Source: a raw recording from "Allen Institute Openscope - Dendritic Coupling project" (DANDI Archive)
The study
Awake, head-fixed mice, free to run on a wheel, watch visual sequences that become familiar and are later violated. The project asks whether coupling between apical dendrites and cell bodies of pyramidal neurons depends on how well visual input matches predictions.

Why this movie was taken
It is one excerpt of many sessions, not chosen for its content, and may be uneventful. Male mouse 690226 (Cux2-CreERT2;Camk2a-tTA;Ai93, 163 days old), posteromedial visual area; two-photon GCaMP6f in layer 2/3 pyramidal neurons, brighter when calcium rises with activity. Two planes were recorded simultaneously: left, nominal 48 µm, aimed at apical dendrites (may include upper somata); right, nominal 163 µm, aimed at cell bodies. Bright cells can ghost at the same spot in the other panel. Clip 0 to 50.11 s, 160 frames, about 0.3 s apart, each averaging 3 raw frames (9.5 Hz), so fast events are blurred. Gabor sequences run throughout (four 0.3 s images, 0.3 s blank, every 1.5 s); pattern-violating sequences at 7.9–13.6, 27.4–30.1 and 43.9–48.1 s. Mean running speed stays within about 1 cm/s of zero. Motion-corrected and denoised by the authors; fixed contrast set separately per panel, gamma 0.7. Scale not recorded.

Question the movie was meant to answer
Does activity in each plane change over time, and does it differ between regular and pattern-violating sequences or between the two depths?

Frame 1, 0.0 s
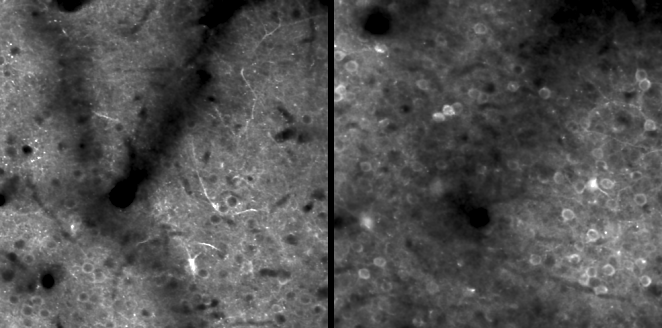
Layer 2/3 pyramidal neurons in this posteromedial visual area are sampled at two levels of their circuit. Their apical dendrites climb toward the brain surface, where, as known from other work, they receive much long-range feedback, while basal and perisomatic inputs lie deeper. Spikes open calcium channels at the soma and can propagate back into the dendrites; strong apical input can also evoke local dendritic calcium events. GCaMP6f reports both, and the experiment asks whether the coupling between them shifts when a familiar image sequence is violated.

At the start, the mouse is nearly stationary and a regular sequence is running. The deep plane contains many somata seen as rings, because the indicator fills the cytoplasm and is largely excluded from the nucleus. A few are much brighter, including a close pair; they could be active, or simply express more indicator, and one frame cannot separate these. The shallow plane is mostly fine neuropil crossed by a few thin, bright processes, with one bright cell-body-like structure giving off branches. Faint rings around dark centres suggest this plane also reaches upper layer 2 somata. Blood vessels exclude the indicator and shadow the tissue beneath, so weak signal there does not mean silent neurons.

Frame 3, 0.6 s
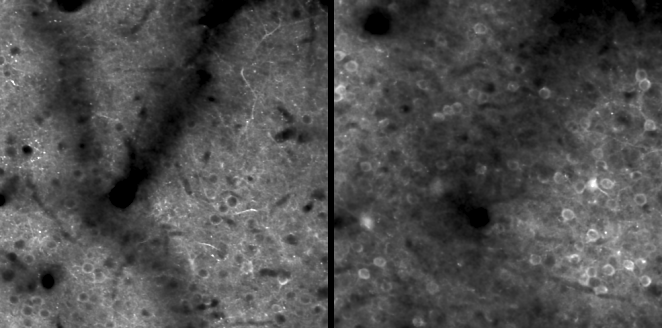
Several neurons are finishing calcium transients at both depths. In the deep plane, the bright close pair fades stepwise until its cells resemble their faint neighbour, so their earlier brightness was largely activity rather than high indicator expression. In the shallow plane, the branched structure loses most of its signal within 0.3 s, and the long dendrite beside the large vessel dims along its visible length. The surrounding somata and vessels keep their outlines, arguing against a focus shift. As calcium is pumped out or buffered, GCaMP6f unbinds it, which fits this fast decline.

Activity also passes to other cells. A soma in the crowded deep group flares at 0.3 s and partly decays by 0.6 s, while a short process lights up near the shallow plane's edge. The brightest deep cell with a process barely changes, so it probably has high baseline indicator or sustained calcium. These sparse, asynchronous events occur during a regular sequence. Whether the dimming dendrites belong to the dimming somata cannot be traced here.

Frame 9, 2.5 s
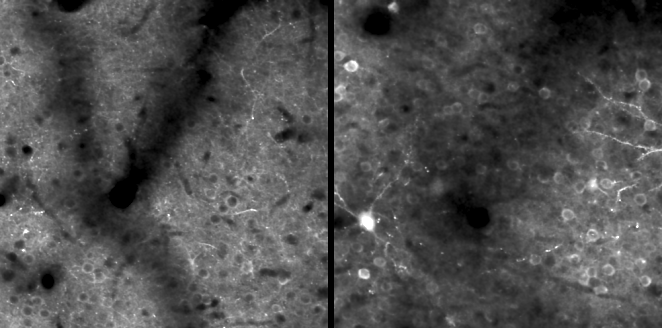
Several neurons now fire in succession, and activity reaches the deep plane's dendrites. One strongly filled soma near that plane's edge brightens from about 1.9 s and is still climbing at 2.5 s, while its branches become visible on several sides. GCaMP6f rises much faster than this after a single spike, so the cell is probably firing repeatedly, with spikes invading its dendrites and opening calcium channels there. At this sampling, the frames cannot show whether calcium rose first in soma or branches.

A nearby ring-shaped soma peaks earlier, around 1.9 s, and then declines; another flares at 2.2 s. Long branches at the opposite edge light up abruptly at 2.5 s, probably from a neuron outside the field.

In the shallow plane, a branched structure and a soma peak around 0.9–1.3 s and fade. The branched structure lies almost above the filled deep soma, but that soma stays steady then, so neither ghosting nor simple somatic coupling explains its flare. All this occurs without a pattern violation.

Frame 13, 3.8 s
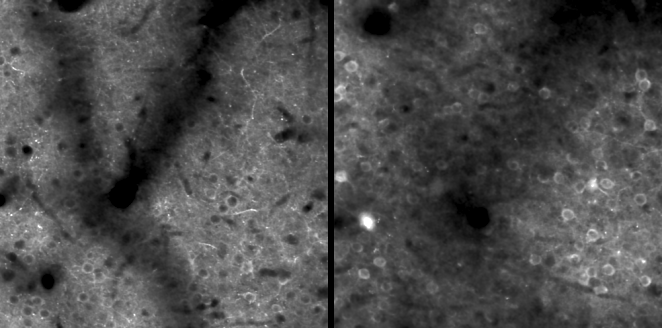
The strongly filled deep neuron is clearing calcium from its dendrites sooner than from its soma. Its branches dim by 2.8 s and are almost lost by 3.2 s, while the cell body remains very bright to 3.8 s. Thin dendrites have more membrane per volume, so pumps probably empty them faster. High indicator content may also slow the somatic decay, and display saturation could hide part of it. The branches at the opposite edge fade almost as quickly, and two ring-shaped somata continue to decline.

Other neurons take over. In the shallow plane, a branched, cell-body-like structure flares at 2.8 s and is nearly back to baseline by 3.5 s. A separate dendrite lights along its length at 3.2–3.5 s, then dims by 3.8 s, when a deep soma at the plane's edge brightens. None of these shallow events has a traceable deep partner, so backpropagating spikes and local dendritic events both remain possible. The sequence is still regular, so this turnover needs no violation.

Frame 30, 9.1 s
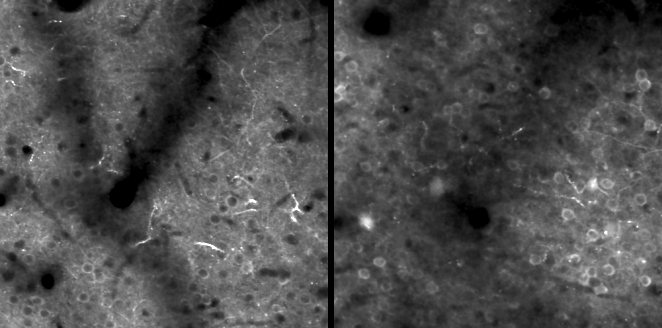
Activity shifts from scattered single somata to many dendrites at once. Until 7.2 s, deep neurons take turns: the edge soma is brightest around 4.7 s, another flares at 6.3 s and is back near baseline by 7.2 s, and one shallow soma lights up briefly. The strongly filled deep neuron clears calcium slowly over these seconds.

Shallow processes flare one after another from about 7.2 s, just before the violating sequences begin at 7.9 s, and the broader group forms only at 8.8–9.1 s. By then, bright branching dendrites stand out across the shallow plane. The filled neuron brightens again, and so does a blurred cell beside the vessel. Thin, partly beaded processes converging on that blurred cell light with it, so they are probably its dendrites, and a small shallow arbor almost above it brightens in the same frame.

In a related experiment in primary visual cortex, only the fourth image of a violating sequence departs from the pattern (PMC10860604). If that holds here, the first unexpected image came near 8.8 s, so the timing would fit a violation response. Spikes in several neurons, arousal or chance could equally explain a single episode.

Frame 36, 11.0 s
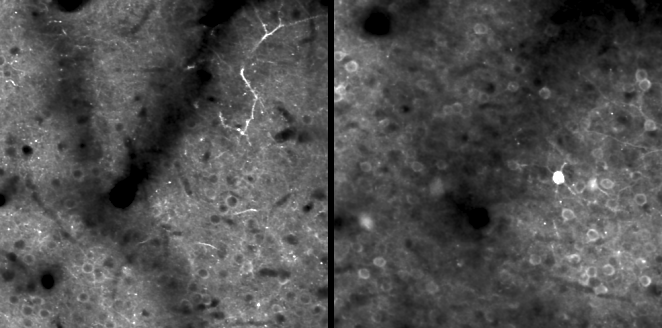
Brief dendritic activity gives way to one strongly active neuron. Most of the shallow dendrites bright at 9.1–9.5 s fade by 10.1 s, so this burst does not last through the violating sequences. Deep branches at the plane's edge flare at 9.5 s, as they did at 2.5 s, then largely clear by 10.1 s. Their recurrence both inside and outside a violation argues against a response specific to it.

After a lull, a ring-shaped deep soma brightens at 10.7 s and is intense at 11.0 s, with its proximal dendrites now visible. The steep, continuing rise suggests a burst of spikes. A long, branching shallow dendrite brightens over the same two frames. It lies to one side of the soma, so ghosting is unlikely; it may be that cell's obliquely rising apical tuft, carrying backpropagating spikes or a dendritic calcium spike. The unseen tissue between planes prevents tracing, and shared input to two neurons could also explain the match.

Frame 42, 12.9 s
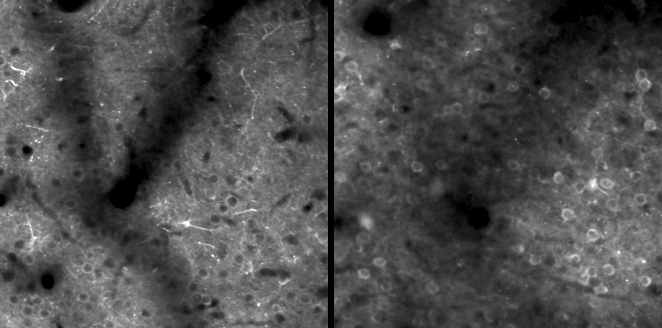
The strongly active deep neuron stops its burst and clears calcium, and its putative dendritic partner follows a similar course. The soma stays intense to 11.3 s, drops steeply by 11.7 s and is ring-shaped again by 12.3 s, while its proximal dendrites fade earlier. The long shallow dendrite holds through 11.3 s and then dims over the same second. Matching rise and decay strengthens the case for one cell, or for two sharing input, though a single pairing cannot decide.

Deep branches at the plane's edge flare abruptly at 11.7 s, along with a short process nearby, and are mostly clear by 12.3 s. Such whole-branch transients probably reflect spikes in a neuron beyond the field. This flare and the one at 9.5 s fall at different points in the sequence, so neither is clearly locked to an image.

At 12.9 s, separate shallow dendrites and a branched structure brighten together, with little somatic activity below. This resembles the 9.1 s episode, again during violations, but shared arousal or chance remains possible.

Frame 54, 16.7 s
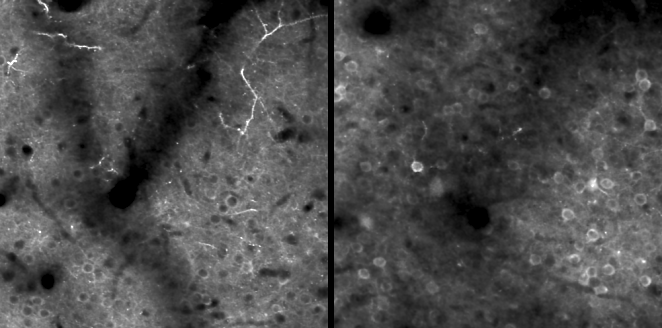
Dendrites across the shallow plane brighten together again, but this time after regular sequences have resumed, which weakens the earlier hint that such episodes are violation responses.

The grouped shallow activity peaks at 13.2 s, with a deep soma at 13.6 s, and is near baseline by 14.2–14.5 s. Another deep soma flares at 14.8 s and largely clears by 15.4 s; a horizontal shallow process flares at 15.8 s, and a branched neuron and a thin dendrite at 16.1 s. By 16.7 s, several widely separated arbors are intense. They include the long arbor beside the large vessel that brightened at 11.0 s, yet the deep soma that was then its apparent partner stays at baseline. That argues against one cell, unless the arbor can fire alone.

The deep soma active at 13.6 s fires again at 16.7 s. The small shallow arbor near it lights only this time, together with the blurred vessel-side cell and its beaded processes, as at 9.1 s. The arbor therefore probably belongs to the blurred cell rather than to this soma. Shared apical input or arousal could explain the wider grouping, as could spikes from several unseen neurons.

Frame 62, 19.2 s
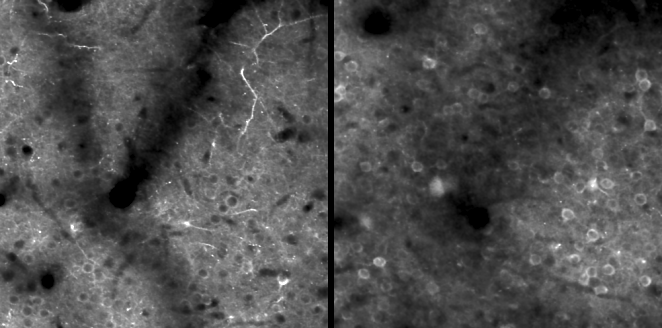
A recurring group of dendrites fires again, separated by a trough in which different processes light up, so this looks like repeated drive rather than one long event. The long shallow arbor beside the large vessel peaks at 17.0 s, dims by 17.7 s and peaks again at 18.6 s. The horizontal process across the vessel does the same after its first flare at 15.8 s, giving three events at roughly the 1.5 s sequence period, each soon after a sequence should begin. Images may therefore drive these neurons. At 17.7–18.0 s, another straight shallow dendrite and small lateral branches are active instead.

The blurred vessel-side cell brightens at 17.0 s and about twice as strongly at 18.6 s. Both times its beaded deep processes and the small shallow arbor almost above it rise in step, then fade within a second while the cell body stays bright. This is the clearest match yet between a deep cell and shallow dendrites, and the shapes differ enough between depths to make ghosting unlikely. The ring-shaped soma bright at 16.7 s stays low at 18.3–18.6 s, so it is an unlikely owner.

The deep edge branches flare only at 17.0 s. By 19.2 s, activity reaches a shallow branched structure and another deep soma.

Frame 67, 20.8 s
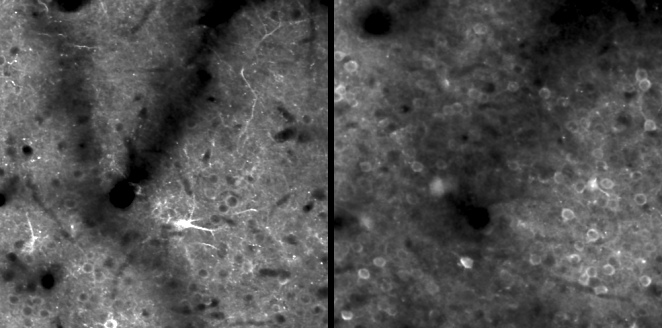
The recurring dendritic drive wanes, and one shallow neuron takes over with the strongest event nearby. The horizontal process across the vessel dims by 19.5 s and flares again at 20.2 s, its fourth event at roughly the 1.5 s sequence period, each within about 0.4 s of a sequence's expected start. The long arbor beside the large vessel recovers only weakly at 19.9–20.2 s, then fades. This repetition supports drive by the images, with a response that shrinks over successive sequences.

The shallow branched neuron near the vessel junction flares briefly at 19.5 s, quietens by 19.9 s, then becomes intense at 20.5–20.8 s, with calcium high in its body-like centre and several branches. This probably reflects a weaker bout of firing followed by a stronger burst; a dendritic spike could contribute. No matching deep soma brightens beneath it, so its cell body may lie in upper layer 2, within the shallow plane itself.

A second shallow arbor, a shallow soma and two widely separated deep somata join by 20.8 s, and the neuropil at both depths brightens diffusely by several percent. This is the broadest shallow activity so far, and it comes during regular sequences, so widespread recruitment needs no violation.

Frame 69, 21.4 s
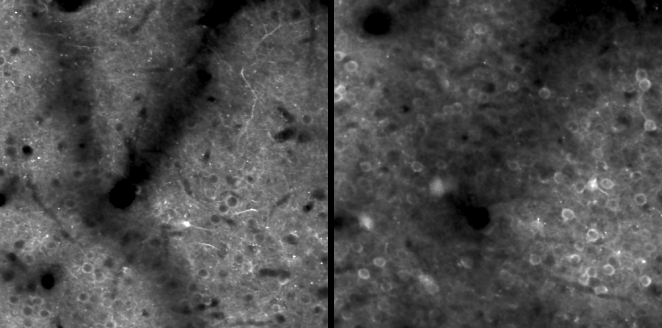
The burst in the shallow branched neuron ends, and calcium clears from its branches before its centre. Most branches are dim by 21.1 s, while the body-like core stays bright and shrinks to a small spot with one process by 21.4 s. As in the filled deep neuron earlier, thin dendrites probably clear faster because pumps serve a smaller volume, though saturation may hide some early decline in the core. A separate process alongside remains bright, so it probably belongs to another neuron or is still being driven.

The second shallow arbor and two deep somata also fade, one soma more gradually than the other. Meanwhile the strongly filled deep neuron, nearly beneath that arbor, brightens modestly from 21.1 s, without its branches becoming visible as they did at 2.5 s; this bout is probably weaker. Their opposite time courses argue against ghosting and offer no support for simple coupling. Another blurred deep soma and short processes light only at 21.4 s. With regular sequences continuing, active neurons again replace one another without a violation.

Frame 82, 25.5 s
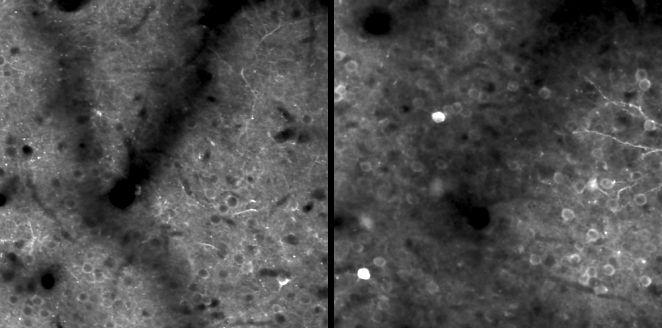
Activity thins out, then several neurons fire strongly together, still during regular sequences. At 22.1 s one deep soma and its fine process flare, as does a shallow cell-body-like structure with a long process; both have largely cleared by 23.3 s. The strongly filled deep neuron has a brief bout at 22.7 s. A straight shallow dendrite brightens from 23.6 s, peaks at 24.0 s and is nearly clear by 24.9 s, when a curved one nearer the plane's edge peaks.

One ring-shaped deep soma fires in repeated bouts: it brightens at 22.7 s, strongly at 24.0 s, dips by 24.9 s and is intense at 25.5 s, its dark nucleus lost, probably through display saturation. The branched shallow arbor to one side of it rises at 25.2 s, just before this last peak. However, the arbor was quiet during the nearly equal bout at 24.0 s, and far brighter at 20.8 s when this soma barely changed. They are therefore probably separate cells that happened to be active together.

A second deep soma becomes intense at 25.5 s, and the deep edge branches flare again. Their recurrence here, before the next violation, further argues against a violation-specific response.

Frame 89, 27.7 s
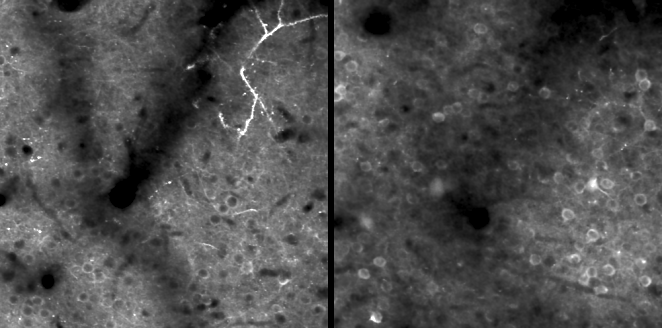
One shallow neuron's arbor now carries the strongest dendritic event of this interval. Near baseline at 27.1 s, its branches brighten together at 27.4 s and are intense by 27.7 s, when small dots beside the shafts, probably spines, stand out. Such wide invasion suggests a burst of backpropagating spikes or a dendritic calcium spike. No soma beneath it brightens; the faint deep process directly below is probably a ghost. A deep soma at the far edge rises simultaneously, but its distance makes a shared cell unlikely.

The rise coincides with the start of the violating sequences. However, this is probably the long vessel-side dendrite that fired repeatedly during regular ones, so the match may be chance.

Beforehand, both intense deep somata decayed over about a second, while the deep edge branches cleared faster, after 25.8 s. Shallow and deep processes near the opposite edge flared around 26.2–26.5 s; their differing shapes argue against simple ghosting.

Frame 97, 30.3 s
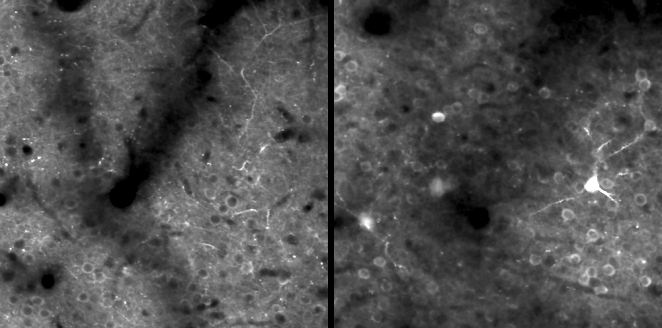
A second strongly filled deep neuron now fires, on the opposite side of the field from the one that burst at 2.5 s. This is the brightest cell with a process that barely changed at the start. Quiet through 29.6 s, its soma and branches brighten by 29.9 s, just before the violations end, and are intense at 30.3 s, consistent with repeated spikes invading its dendrites.

Several short shallow processes, lying around the point above the soma, light in the same two frames. A faint soma-shaped patch directly above the cell is probably a ghost. A forked process to one side and a straight one beyond the soma have no counterpart in the deep plane, so they may be cuts through its apical tuft, though shared input to another cell remains possible. The first filled neuron, at the opposite edge, fires at 30.3 s too, as do the blurred vessel-side cell and the small arbor above it, so several cells share this moment.

The large shallow arbor loses most of its calcium between 28.0 and 28.7 s, its spines and finer branches most completely, so its burst ends while violations continue. The oval deep soma that was intense at 25.5 s flares again at 28.7 s, dips by 29.6 s and is bright once more at 30.3 s, so it probably fires in separate bursts.

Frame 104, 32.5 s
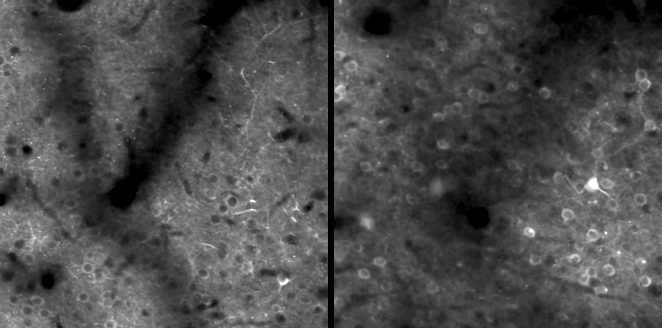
The second filled neuron stops its burst, and its branches clear calcium far sooner than its soma, as the first filled neuron's did after 2.5 s. They are largely dim by 30.6 s, while the cell body stays very bright to 32.5 s. Several short shallow processes around the point above it fade over the same 0.3–0.6 s, which strengthens the case for one cell's tuft. However, at 32.5 s other short processes nearby light up without the deep branches brightening. They probably belong to other neurons, or carry local dendritic events, so nearness alone is weak evidence of coupling.

Regular sequences have resumed, and brief firing passes between cells. The first filled neuron fades gradually. A ring-shaped deep soma and its thin process flare at 30.9–31.2 s and are near baseline by 31.8 s, while the oval soma clears. A shallow edge soma flares at 31.2–31.5 s and fades by 32.1 s. A shallow cell-body-like structure brightens around 31.2 s, weakens, then recovers by 32.5 s, when another deep soma joins.

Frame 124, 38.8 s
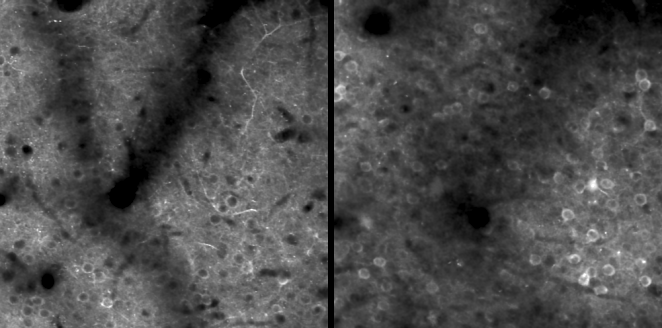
The second filled neuron bursts again, within regular sequences, and again its firing coincides with dendritic calcium above it. At 33.4 s its soma and branches are intense, and the same short shallow processes light around the point over the soma as at 30.3 s. The different processes that were bright at 32.5 s, when its branches were quiet, are now dim. This selectivity strengthens the case for its tuft. The forked shallow process is about twice as bright as at 30.3 s, although the deep branches are similar or slightly weaker. If it is the tuft, its calcium is not a fixed fraction of the basal signal; extra apical input could have boosted it.

The large vessel-side arbor also flares at 33.4 s, but it brightens about twice as strongly at 36.9–37.2 s while the deep branches stay dim. It is therefore probably another neuron. Both sets of dendrites clear by 34.7 s, whereas the filled soma fades gradually towards 38.8 s. Heavy calcium buffering by the indicator, or low-rate firing, could prolong that decay.

Elsewhere brief events continue. A shallow cell-body-like structure flares at 35.6 s and again, about one sequence later, at 37.2 s. A distant deep soma flares at 35.6 s, a blurred deep cell at 36.6 s, and single somata at both depths brighten by 38.8 s.

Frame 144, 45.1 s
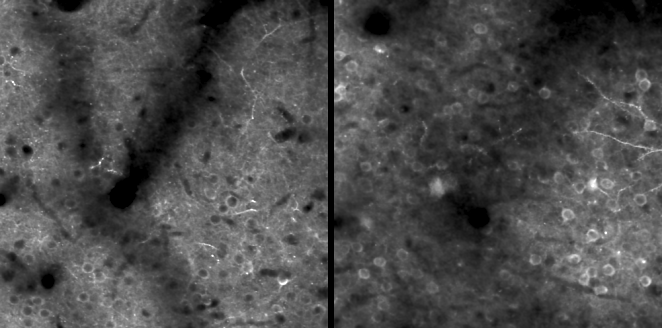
Several neurons fire in brief succession, then a partly new set joins about a second into the violating sequences. At 40.0 s the shallow branched neuron and the second shallow arbor flare together, as they did at 20.8 s, with one deep soma near the vessel. The vessel-side arbor brightens moderately at 41.0 s, about a third as strongly as at 36.9 s, and is near baseline by 41.9 s. Separate shallow processes near the opposite edge flare at 41.9–42.2 s and weaken by 42.9 s.

The deep edge branches are intense at 42.2–42.6 s, during regular sequences, and flare again at 45.1–45.4 s within the violation, less strongly. Their larger event thus needed no violation. A ring-shaped deep soma brightens from 44.1 s and fades by 45.1 s.

The blurred vessel-side cell brightens modestly at 39.4 s and around 40.7–41.0 s, and much more at 44.8–45.1 s; each time the small arbor almost above it lights too, and its beaded deep processes do so clearly at 44.8 s. Their repeated agreement favours one cell, though overlap or shared drive remains possible. The activity near 45 s could reflect violation or arousal, but it involves only a few structures, and much broader episodes occurred during regular sequences.

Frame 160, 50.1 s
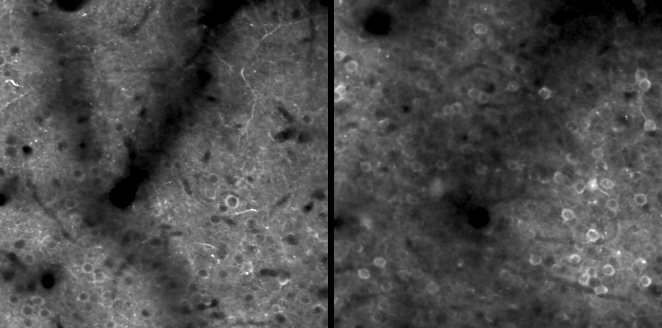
The activity near 45 s breaks up within a second, while violations continue, and single neurons again take turns. By 46.0 s the thin beaded deep processes are nearly gone and the small arbor above the blurred vessel-side cell has cleared, while that cell fades more slowly. This order fits a tuft emptying before its soma, but does not prove they are one cell. The deep edge branches are also nearly clear by 46.0 s.

At 46.0 s a ring-shaped deep soma flares with scattered bright dots around it, probably its dendrites cut crosswise and invaded by spikes. A shallow cell-body-like structure is intense at the same time and decays gradually. Another deep soma flares at 46.6 s. Two shallow branches that were bright at 9.1–9.8 s light again at 47.0 s, both times during violations, but one such repeat among many structures could be chance. The large vessel-side arbor fires once more at 47.9 s.

After violations end, a deep soma near the vessel is intense at 48.5 s and mostly clear by 50.1 s; two others brighten alongside it. A short shallow process is active at the end. Across this clip, both depths show sparse, changing activity in both conditions, without a consistent violation response by eye.

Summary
Layer 2/3 pyramidal neurons convert spikes and strong dendritic input into calcium entry, reported by GCaMP6f. Activity here was sparse and passed from cell to cell. Two different strongly filled deep neurons brightened together with their branches, one at 2.5 s and again at 30.3 s, the other at 30.3 and 33.4 s, probably through repeated spiking that invaded their dendrites. Each time the branches dimmed within about a second, while the soma stayed bright for longer. A blurred vessel-side cell, beaded deep dendrites converging on it and a small shallow arbor above it rose together at about 9.5, 17.0, 18.6, 30.3 and 45 s. Shallow dendrites brightened in groups at 9.1 and 13.2 s, during violations, and at 16.7–18.6, 20.8 and 40.0 s, during regular sequences; 20.8 s was the broadest. The large vessel-side arbor fired strongly at 17.0, 18.6, 27.7 and 36.9 s, and more weakly at 11.0, 33.4, 41.0 and 47.9 s. By 50.1 s most cells were near baseline. Vessels and resting somata kept their outlines, so the large changes are mostly neuronal activity rather than focus shifts.

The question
The movie answers this partly. Activity clearly changes over time in both planes: compare 0.0, 9.1, 20.8, 30.3 and 50.1 s. No violation response is detectable: the area active at once averaged 0.69% in violating and 0.62% in regular periods in the shallow plane, and 0.53% and 0.50% in the deep plane, well within chance. The broadest shallow episodes, at 17.0, 18.6 and 20.8 s, were all in regular sequences. The depths differ in kind, with mostly dendritic events above and mostly somatic events below, though each plane contains both. They may also differ in timing: several shallow structures fire at a fixed point in the 1.5 s sequence, whereas deep structures show no clear preference. Three violation periods and blurred timing cannot exclude a modest effect or a change in coupling. In primary visual cortex, responses to violations evolved in opposite directions in somata and apical dendrites over days (PMC10860604), which a single excerpt cannot test.

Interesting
First, some shallow neurons keep time with the images. A cell-body-like structure had 12 of its 13 events, and a branched arbor all 12, about 0.6–1.0 s after the expected sequence start, in both violating and regular periods. A horizontal process instead flared just after four successive sequence starts, at 15.8–20.2 s. Different preferred moments would hide this rhythm in a whole-plane average and could explain some grouped events without arousal. Confidence is good for the locking, low for the depth difference, because few deep cells fired often. Aligning the whole session to image onsets, then changing one image, would test it.

Second, the vessel-side cell and the small arbor above it usually rise together, but at 1.3 s the cell brightened about as much as at 9.5 s with no event in the arbor. In layer 5 neurons, about 40% of somatic events fade before the tuft (PMC6974354), so coupling here may vary too. Confidence is moderate that they are one cell, low for varying coupling, since the cell is out of focus and may overlap another. A structural stack through the unimaged depths would test it.

Third, a forked shallow process near the point above the second filled neuron was about twice as bright at 33.4 s as at 30.3 s, while its deep branches changed little. Apical input may have boosted the tuft. Confidence is low, from two events without tracing. Comparing tuft with basal signals over many bursts, then silencing feedback axons, would test it.

